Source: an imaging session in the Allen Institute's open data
# When a mouse quits, inhibitory cells in its visual cortex keep the picture but change state

For 33 minutes a thirsty mouse licked for water whenever a striped pattern turned. Then it stopped, and let most of the remaining turns go by. A quarter of the inhibitory neurons recorded in its primary visual cortex lost most of their ongoing activity, while a smaller group became two to three times as active. A single free drop of water could briefly reverse this. The quietened cells later regained much of their activity, yet the mouse did not go back to work.

Vision carried on throughout. The inhibitory population burst when the pattern turned, signalled which pattern was standing on the screen, and even held a faint negative of the one before. In this session, the inhibitory cells' report of the screen was largely separate from whether the animal did anything about it.

## The circuit and the task

Inhibitory interneurons release GABA and control when, and how strongly, the excitatory cells around them fire. Other work divides them into families. Parvalbumin cells inhibit cell bodies and closely follow local excitation. Somatostatin cells inhibit dendrites. VIP cells mainly inhibit other interneurons, and so can release the circuit from inhibition. Layer 1, just under the brain's surface, has its own types, which receive much long-range input. Here all the families carried the calcium indicator jGCaMP8s and could not be told apart, so every assignment to a family below is a guess.

The recording followed 778 interneurons in one six-month-old female mouse for an hour. They lay in eight planes, 39 to 339 µm deep, under a patch of cortex 400 µm wide. That covers layer 1, layer 2/3 and perhaps the top of layer 4. Each cell was sampled about 9.5 times a second. Activity is given as fluorescence above baseline (% ΔF/F), and changes in it as percentage points.

The task was the first stage at which water must be earned in the Allen Institute's change-detection training (Garrett et al., 2020, eLife). A stationary grating fills the screen and, at unpredictable times, turns by 90° with no blank in between. A prompt lick earns water, and an early lick postpones the turn. A small free drop comes with the first five turns, and again after ten misses in a row. There were four gratings: a vertical and a horizontal one, each with a twin rotated by 180°, which presumably puts the light and dark stripes in different places. A grating stood for a median of 9 seconds, and sometimes for a minute.

The mouse was competent but impatient. In the first 33 minutes it answered 86 of 96 changes, with a median delay of 0.43 seconds. It also licked unprompted about every four seconds, a habit that would by itself have caught roughly 40% of the changes. Its licks per reward dwindled from nine to two as it collected almost 0.9 mL of water, which suggests satiety. After minute 38 it answered 6 of 128 changes. It ran for only two minutes in all, nearly all within the first 14, so running cannot explain the difference between late work and quitting.

## Inhibitory activity shifts between cells as the mouse quits

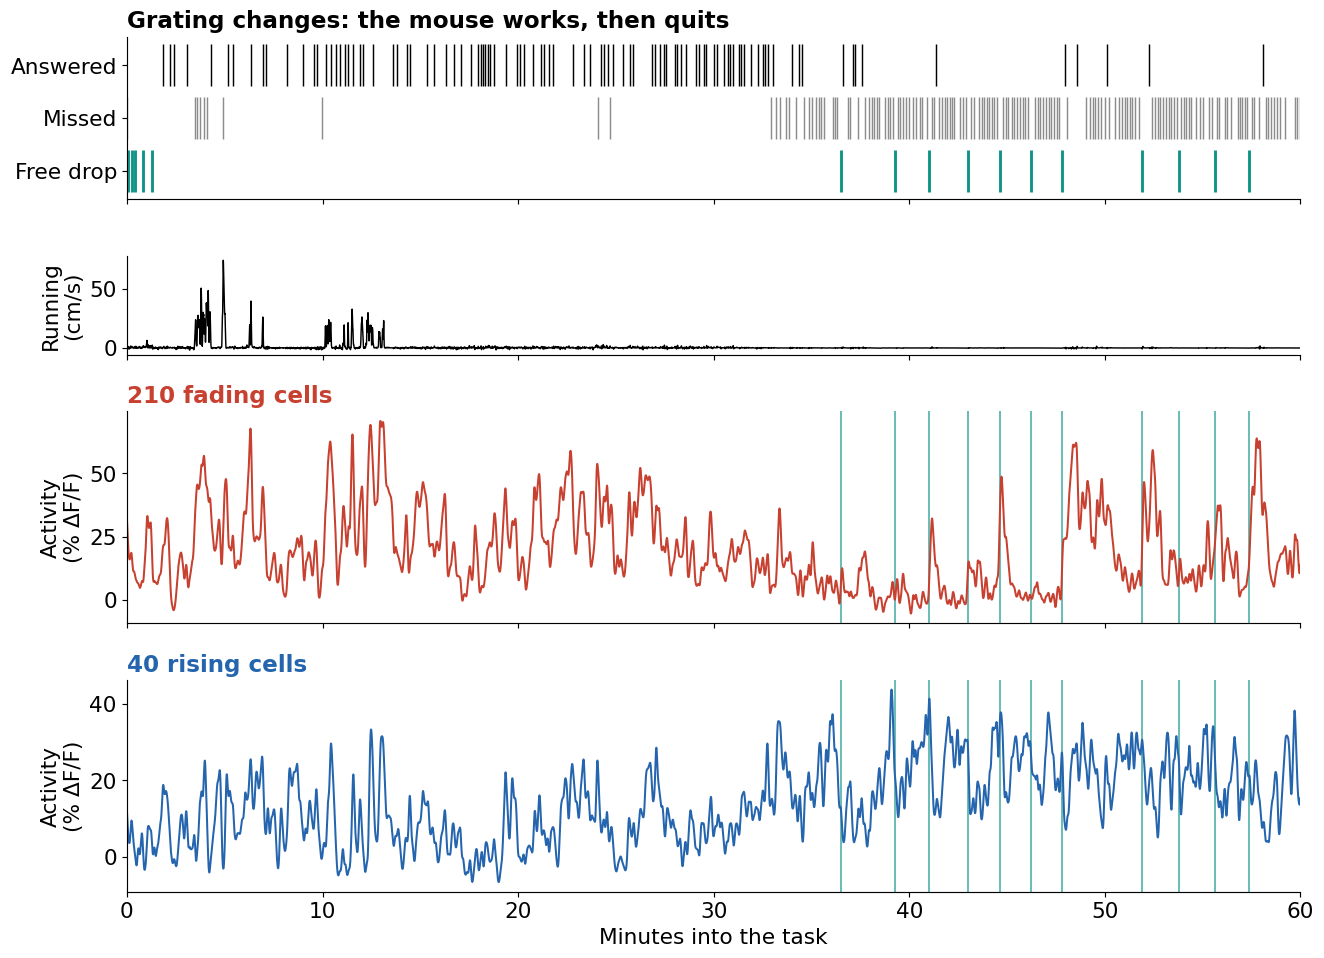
Between work without running (minutes 14 to 33) and the quietest stretch after quitting (minutes 38 to 48), 210 cells, or 27%, lost more than 0.3 standard deviations of their own activity. These fading cells dropped from a median of 19% ΔF/F to 3%. The working mouse fidgeted far more, but even in still moments without licks they fell from 13% to 1%. Forty rising cells, or 5%, gained by the same criterion, going from 7% to 21%. The two groups are the ends of a continuum, and if slow brightening is counted as activity, nearly a quarter of all cells rose.

The fading cells were concentrated in layer 2/3. They made up 44% of the interneurons between 152 and 258 µm, but only 2 of the 83 in the dim, shallowest plane. They were also cells that running had excited early in the hour, by a median of 1.1 standard deviations against 0.1 for the rising cells. Their decline began before the mouse gave up. Their activity had nearly halved by minutes 28 to 32, while it was still answering reliably.

The fading did not last. In the final 12 minutes these cells were back at 21% ΔF/F, or about two-thirds recovered if slow changes in brightness are counted. The mouse still answered only 4 of 65 changes, and the rising cells stayed high. Low activity in the fading cells thus marked one spell of quiet, and was not needed for the mouse to stay off the task.

The split resembles a known ordering. In mouse visual cortex, VIP cells and several other types are most active during arousal, whereas parvalbumin basket cells and some somatostatin and neurogliaform cells favour quiet, synchronized states. The ordering follows the cells' expression of excitatory and inhibitory acetylcholine receptors (Bugeon et al., 2022, Nature). Falling arousal, with less acetylcholine, is a plausible cause here, although there was no pupil measurement to confirm it. The two groups were not simple opponents, however. During work their fluctuations ran together (correlation 0.58), and in the quiet stretch they were unrelated (0.01). They probably share local drive, with state signals setting their levels.

## A free drop briefly undoes the change

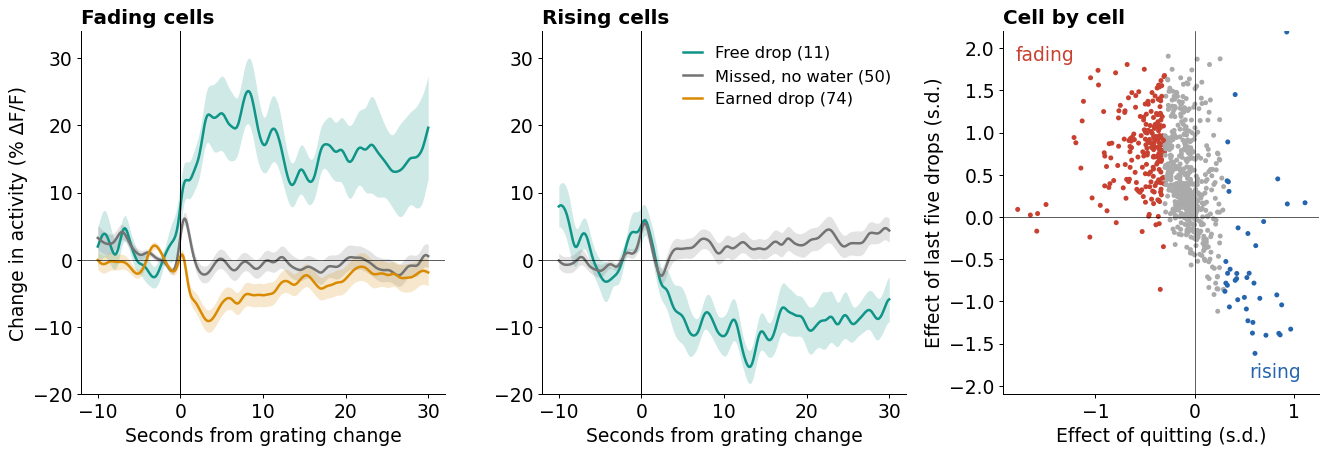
Eleven free drops arrived after the mouse began to give up. The task's counting rule set their timing, which makes them a small natural experiment. From 2 to 10 seconds after a drop, the fading cells gained 21 points and the rising cells lost 8. The same grating changes without water left the fading cells where they were. Sliding the drop schedule onto other trials never produced an effect as large, in 154 tries. At 20 to 30 seconds the fading cells still averaged 15 points up, but mostly because of three drops after which the mouse grew restless. After the other eight, only 4 points remained. Shading in the figure shows the standard error across trials.

The last five drops came after the periods used to define the groups, so they are an independent test. They raised 202 of the 210 fading cells and lowered 31 of the 40 rising cells. The remaining cells rose on average half as much as the fading ones. Bleaching or a slow loss of focus would not reverse within seconds of a drop, so most of the fading was a change of state.

Drinking did not seem to be needed. After eight of the eleven drops no lick was registered for at least ten seconds, and the rise was just as large, at 22 points. The mouse often fidgeted but never ran, and much of the rise remained in moments when the wheel was still. Single drops varied widely, from no effect to 46 points, and in two cases the rise had begun just before the drop.

Earned water did nothing of the kind, although each earned drop was twice the size. About three seconds after an answered change the fading cells were 7 points down, whereas after a free drop they were 19 points up. The dip appeared only when the cells started high, but even from a low starting level, earned water raised them by only 1 point. The five free drops that opened the session did not raise them on average either, so the animal's state may matter more than whether the water was earned.

Other work shows that rewards and punishments recruit VIP cells across the cortex early in learning (Szadai et al., 2022, eLife). The response here looks more like an awakening than a signal of value. A plausible guess is that the click of the valve, or the touch of water, roused a drowsy animal and triggered a release of acetylcholine or noradrenaline. An animal that is already alert would have little to be roused from.

Restoring the cells did not restore the behaviour. Late in the session, when the fading cells were above their typical working level, the mouse answered 5 of 32 changes. That beats the 1 of 96 it answered otherwise, but is far from the earlier 90%. The cells seem to track alertness more closely than willingness to work.

## Two kinds of event recruit most interneurons

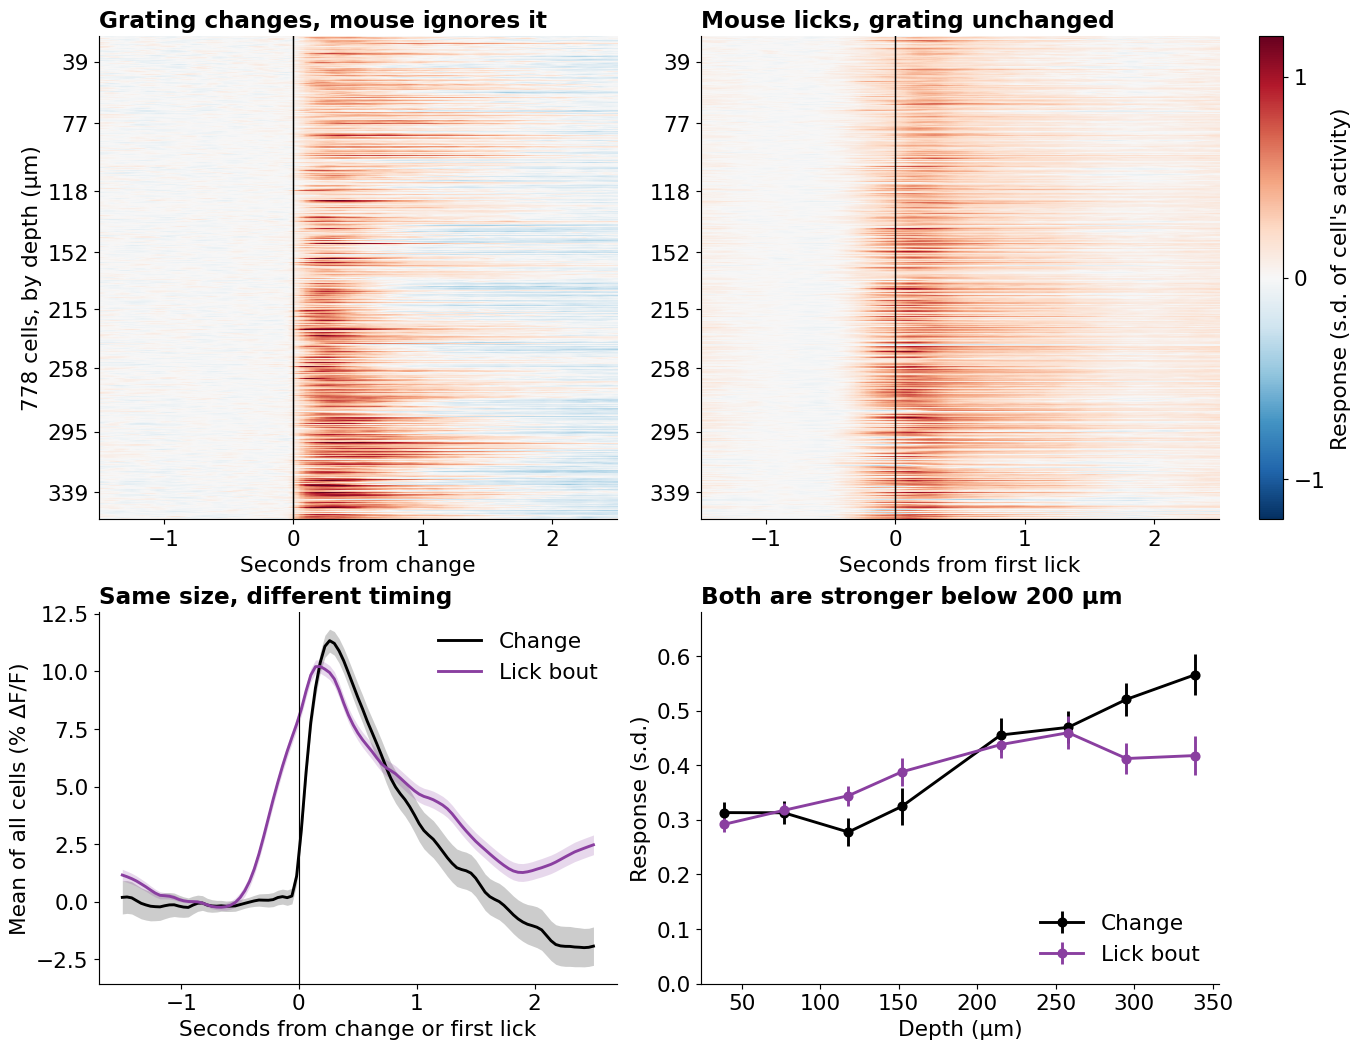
**A change of grating drives a burst, whether or not the mouse responds.** Across 117 ignored changes, 87% of the interneurons were reliably excited and about 1% were suppressed. The population reached half its peak in about 0.1 seconds, peaked at 0.3 seconds and had fallen by half at 0.8 seconds. These times probably run some tens of milliseconds early, since the rise starts sooner than signals could arrive from the eye. Most strongly responding cells reached half their peak within 0.2 seconds, in an order that repeated across separate sets of trials (rank correlation 0.66).

The burst was stronger in deeper cells. Measured against each cell's own variability, as in the figure, it was level down to 152 µm and 1.8 times as large in the deepest two planes. In ΔF/F the range looks far wider, from 2.4 points to 15, but mostly because the detector's constant background dilutes the dim layer 1 signals. The gradient fits the known flow of excitation from the thalamus into layer 4 and up into layer 2/3.

The burst was no weaker after the mouse quit. It averaged 9.8 points for ignored changes and 7.7 for answered ones, which started from a higher level. Those trials come from different halves of the hour, so the difference cannot be credited to the decision itself. It does show that the misses were not a failure of the change to reach visual cortex.

**An unprompted lick comes with a wave just as large.** In 304 bouts of licking at an unchanged grating, 92% of the interneurons were excited and 3% were suppressed. The wave averaged 9.2 points. It began about 0.3 seconds before the tongue touched the spout, at about the time the wheel first registered the body's movement. Cells deeper than 200 µm reached half their peak 0.16 seconds before the lick, and cells shallower than 100 µm followed 0.1 seconds later. The order of cells was repeatable (0.78), but bore little relation to their order after a visual change (0.15).

Cells with a large visual burst tended to have a large lick wave (correlation 0.5). A cell's response to running said little about its lick wave (about 0.2). Brief actions and sustained arousal thus appear to weight the population differently.

Movement of the brain under the microscope is an unlikely cause, because the wave had the same sign in nearly all cells and did not grow with the size of the wheel jolt. Glow from surrounding fibres does not explain it either: with that background subtracted in full, 80% of cells kept the wave and 70% kept the visual burst.

The wave was not special to licking, since 34 twitches of the wheel without licks brought a rise of 6 to 9 points. Part of it may be a general signal that movement is starting. Acetylcholine and noradrenaline axons in the cortex are known to become active with even small facial movements (Collins et al., 2023, eLife).

But the wave also carried the picture. Although its average was similar for all four gratings, individual cells had favourites. On separate trials they gained 11 points under their favoured grating and 7 under their least favoured, compared with 14 and 7 for the visual burst. The wave alone identified the grating in 77% of bouts, against a chance level of 25%. Movement may amplify visual input, or an accompanying eye movement or blink may refresh the image on the retina.

The two events did not add up. When the mouse licked in answer to a change, activity just after the lick stood 5 points above baseline, where the lick wave plus the burst to an ignored change predicts 16. Perhaps the first burst briefly uses up a shared source of excitation. Alternatively, the wave may belong mainly to actions that the mouse starts by itself.

## The standing picture and its negative

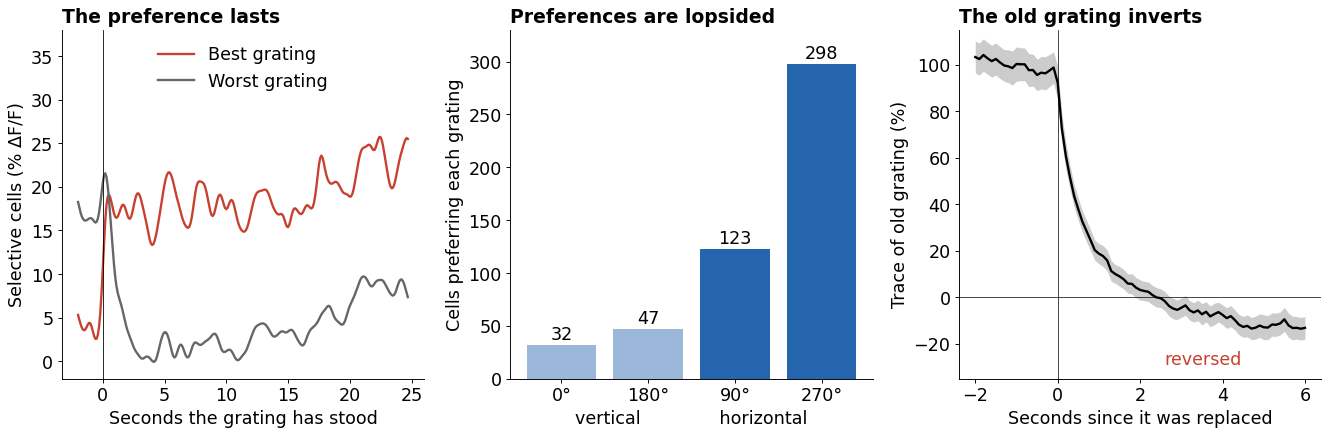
**Interneurons keep signalling a grating that does not move.** From 2.5 to 6 seconds after a change, when the burst was over, 500 cells (64%) had activity that depended on which grating was present. The share rose from 46% in the shallowest plane to 84% in the deepest, where signals were also brighter. Shifting the grating sequence in time left almost none.

This signal scarcely adapted. During 19 long presentations without running, the gap between a selective cell's best and worst grating averaged 17 points in the first few seconds and 15 points at 21 to 25 seconds. At that late time the population still identified 18 of the 19 gratings. Small eye movements may help to keep the signal from fading. It also survived quitting. A readout fitted only to the working period named the correct grating, out of four, on 115 of the 117 ignored trials.

Preferences were strikingly lopsided. Of the 500 selective cells, 421 preferred a horizontal grating, and 298 preferred the same one. Average activity was 10% ΔF/F under horizontal stripes and 6% under vertical ones. The mouse gained nothing obvious from this, answering 41 of 48 turns to horizontal and 45 of 48 turns to vertical.

Orientation was not the whole story, because 42% of all cells distinguished a grating from its 180° twin. Among cells that separated the two vertical gratings, the share favouring one of them climbed from 18% on one side of the imaged patch to 65% on the other. One possible reason is that so small a patch views only a small part of the screen. Its neurons see much the same stripe or edge, and interneurons that pool their neighbours' output inherit the bias. Stripe position alone would not, however, explain why the horizontal twins were weakly mapped in a similar direction. The excess of horizontal preferences may reflect where the stripes happened to fall, and need not hold for interneurons elsewhere.

**The previous grating leaves a reversed trace.** Four to six seconds after a change, the population still revealed which of the two twins had been shown before it, on 89% of trials against a chance level of 50%. The same test for the upcoming grating gave 48%, so slow drift does not account for this.

Lingering calcium would leave a fading copy of the old activity pattern, and at first that is what appeared. But the copy crossed zero after about 2.4 seconds and then inverted. At 4 to 6 seconds the population leaned towards the old grating's twin, with 11% of the original strength (standard error 2%). The inversion was present both during work (13%) and after quitting (10%).

This is what a negative afterimage would look like in a cortical circuit: pathways driven by one arrangement of light and dark tire, and the opposite arrangement gains a temporary advantage. Both retinal rebound and cortical adaptation have been proposed as sources of human afterimages (Dong et al., 2017, Scientific Reports), and this recording cannot choose between them. Two results call for caution. Longer exposure did not clearly deepen the inversion. The inversion alone also pointed to the right grating on only 62% of trials, so the trace contains more than a simple negative.

## What this adds up to

In this one mouse, inhibitory activity in the upper visual cortex had at least three parts. A brief, widespread surge accompanied both visual changes and the animal's own movements. A steady, selective pattern described the image and its recent past. A slower state signal shifted activity between cells over seconds to minutes, and a free drop of water could briefly reverse it.

The slow signal changed as the mouse quit and then partly returned without the behaviour, while the visual signals stayed largely intact. That suggests the decision to stop responding took effect beyond this circuit, although the excitatory cells that carry its output were not recorded. The clearest prediction concerns identity: if these neurons are later typed by their genes, the fading cells should be rich in VIP and other arousal-driven types, and the rising cells in types that acetylcholine inhibits.

